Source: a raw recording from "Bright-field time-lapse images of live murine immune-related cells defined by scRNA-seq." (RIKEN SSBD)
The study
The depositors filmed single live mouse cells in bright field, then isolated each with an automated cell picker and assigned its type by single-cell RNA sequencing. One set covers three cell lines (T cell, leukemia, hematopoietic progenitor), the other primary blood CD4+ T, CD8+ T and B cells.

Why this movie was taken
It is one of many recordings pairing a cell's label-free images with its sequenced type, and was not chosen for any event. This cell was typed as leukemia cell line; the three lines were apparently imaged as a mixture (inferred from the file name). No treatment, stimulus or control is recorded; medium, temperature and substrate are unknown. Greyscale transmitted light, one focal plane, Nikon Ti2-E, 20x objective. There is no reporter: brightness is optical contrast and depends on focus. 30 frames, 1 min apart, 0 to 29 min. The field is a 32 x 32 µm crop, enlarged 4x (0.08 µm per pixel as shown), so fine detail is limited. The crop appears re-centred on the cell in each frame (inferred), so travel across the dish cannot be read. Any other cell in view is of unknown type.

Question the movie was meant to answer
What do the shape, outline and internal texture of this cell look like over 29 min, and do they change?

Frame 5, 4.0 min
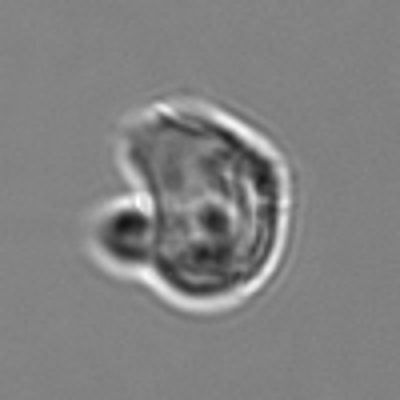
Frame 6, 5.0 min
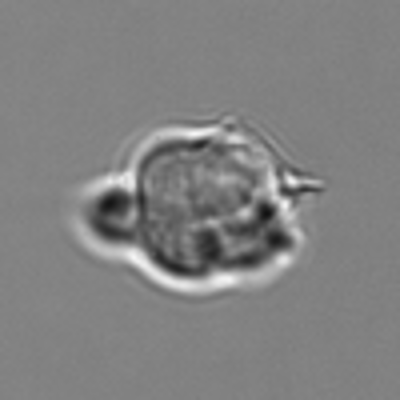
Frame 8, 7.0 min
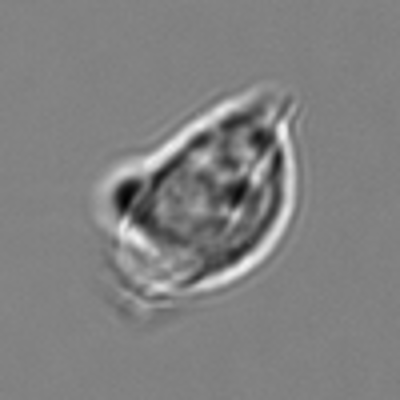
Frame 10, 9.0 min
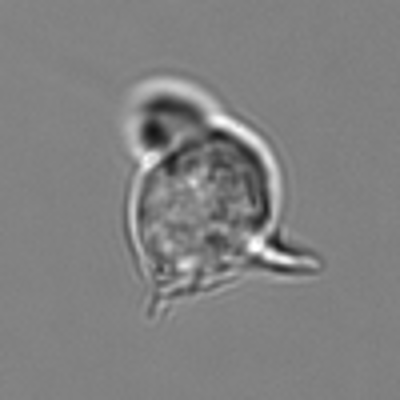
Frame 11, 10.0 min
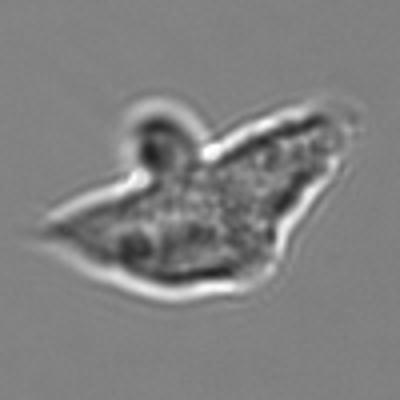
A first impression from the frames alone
Two kinds of protrusion seem to occupy different territories: thick lobes beside the knob, thin sheets mostly opposite. Seen: blunt, broad-haloed lobes or arms repeatedly emerge next to the knob across a deep notch (4, 8, 10, 15-16, 19 and 26 min). Low-contrast sheets and ragged margins lie mainly on the far side (3, 17, 19-23 and 28 min). The 7 and 24 min sheets are exceptions, closer to the knob. Established: contractile cortex favours pressure-driven blebs, whereas Arp2/3-driven actin makes lamellae. Inference: the cell may keep a contractile, bleb-prone domain around the knob and an actin-protrusive domain opposite, running both modes at once. The notes treat lobes mostly one by one and map only the sheets to the knob.

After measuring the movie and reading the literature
Thin edge opposite knob; thick lobes not general
In the usable frames of four of four filmed mouse leukemia cells, the edge was fainter on the side away from a knob that is probably the cell's tail; thick lobes on the knob's flanks stood out clearly in only one of the four, and nothing shows that they are pressure-driven blebs.

The first reader saw two territories on one leukemia cell: thick lobes beside a knob and thin sheets opposite. No test here can decide bleb against actin sheet: frames are a minute apart, nothing reports actin or myosin, and travel is hidden. What can be tested is where faint and bright edges lie.

The thin half holds. Outside the knob sector, halo falls from 71.9 near the knob to 50.8 on the far side, and the faintest margin lies further from the knob than average in 24 of 29 frames (p 8e-4). The same holds in 3 of 3 other leukemia movies: 19/20, 16/18 and 12/13 usable frames. Knobs could be marked in only 25, 18 and 17 of 30 frames there, and in plate6_56 the knob is not continuous. The T-cell and progenitor movies show no knob, so the claim covers four leukemia cells. Focus height and the pointed poles of elongated cells may contribute; neither was excluded.

The lobe half is weak. In this cell halo and angle are linked (rho -0.33 to -0.51 across settings), but the other three give +0.38, -0.38 and -0.05, none significant, and a cruder detector gave -0.14. Of nine large bright-haloed protrusions, seven sit on the flanks and one, at 8 min, is truly beside the knob. Fifteen faint ones have a median of 140 degrees against 84 (p 0.011, optimistic). Halo is continuous, does not track protrusion width, and arms at 10 and 19 min taper to faint tips.

The best explanation, as inference, is standard leukocyte polarity: knob as uropod, ragged far margin as leading edge. Faint streaks trail from the knob in two of four cells (27/29 and 17/17 frames) but not measurably in the other two (3/7 and 12/20). They may be retraction fibres. The lobes may be sideways pseudopods of a turning cell: its knob swings a median 22 degrees per minute. Against that, plate7_12 swings 18 without large flank lobes.

The bleb-prone domain around the knob is not supported. A review places bleb-suppressing linkers at the rear and blebs at the front. The nearest paper opened, PMC2808253, describes front lamellipodium and rear uropod in T cells including a leukemic line; sheets and blebs in one cell are also known. The record reports none of this and no source paper was found. What is left as new is a flank preference of bulky lobes in one cell of four, needing blind scoring and fast actin, membrane and myosin imaging.

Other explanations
1. First reader's idea: a contractile bleb-prone domain around the knob and an actin-protrusive domain opposite. For: in this cell thick protrusions are nearer the knob (medians 84 vs 140 deg). Against: one of nine is truly beside it, sorting is not significant in 0 of 3 other cells showing it, the 10 and 16 min arms are tapered and granular, and width does not track halo. Its deciding tests (fast actin, membrane and myosin imaging, inhibitors) cannot be run here. A review places bleb-inhibiting linkers at the rear and blebs at the front, though it notes rear myosin in some cells. About 8%.
2. Focus and height: the knob end is lifted and the far edge lies near the substrate, so halo reflects height. For: continuous halo, broad dark knob halo, halo reversing with focus in 9_43. Against: sheets also differ in outline and raggedness. About 50% as a part cause, 10% as the whole.
3. Pole geometry: tips of elongated cells have low halo whatever their nature. For: tapered arm tips are faint. Radius matching was not done. About 35% as a part cause, 10% as the whole.
4. Knob is debris, a dying bleb or a second cell. Against: recurs in 4/4 leukemia cells and looks continuous with the body; but it is not continuous in time in 6_56. Under 10%.

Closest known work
Nearest: PMC2808253 (opened at passages). Migrating T cells, including CCRF-CEM leukemic T cells, have a lamellipodium in front and a uropod behind; nocodazole gives bleb-like protrusions with frequent turning. Same: front sheet and rear knob. Differs: human, drug-induced blebbing, and no map of lobes around the uropod in the passages read. What is left as new: at most a flank preference of bulky lobes in one cell.
PMC7010256 (opened): primary human chronic lymphocytic leukemia cells polarise into leading edge and uropod. Same polarity; no blebs mapped in the passages read.
PMC9763939 (opened): live imaging of human B-leukemia lines with pronounced uropods under confinement. Same polarity; different cells and conditions.
PMC3989058 (opened): review stating that cells can form lamellipodia and blebs at the same time. Same: mixed modes; differs: mainly embryonic and cancer cells.
PMC9337749 (opened): review; bleb-inhibiting linkers enriched at the rear and blebs biased to the front.
PMC7028084 (opened): Arp3 knockdown causes T-cell blebbing, frequently at the leading edge. Differs in position.
PMC4749172 (opened): Walker carcinosarcoma sublines use blebs or lamellipodia; separate sublines.
PMC4773234 (abstract only): mesenchymal precursors combine blebs and lamellipodia at the leading edge. Not opened.

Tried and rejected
First protrusion detector missed the 8 min lobe and kept knob pieces; its rho of -0.59 was driven by the knob and fell to -0.14 without it. Rebuilt with an eroded mask at three settings. Ring-averaged streak test found nothing in any of four cells, including 9_43 where streaks are plain by eye, so it is insensitive. Fan test gave 29/29 in main, 17/18, 10/17 and 16/25 elsewhere but had unequal geometry; repeated from the margin with an 18-pixel (1.4 um) gap it gave 27/29, 17/17, 3/7 and 12/20. Dark-halo frames of 9_43 and frames without a clear knob were left out. Knob positions are one observer's marks, not blind. Not run, for lack of calls: shuffled knob angles, radius-matched margin, independent scoring. Bleb versus lamella kinetics cannot be read at 1 min.

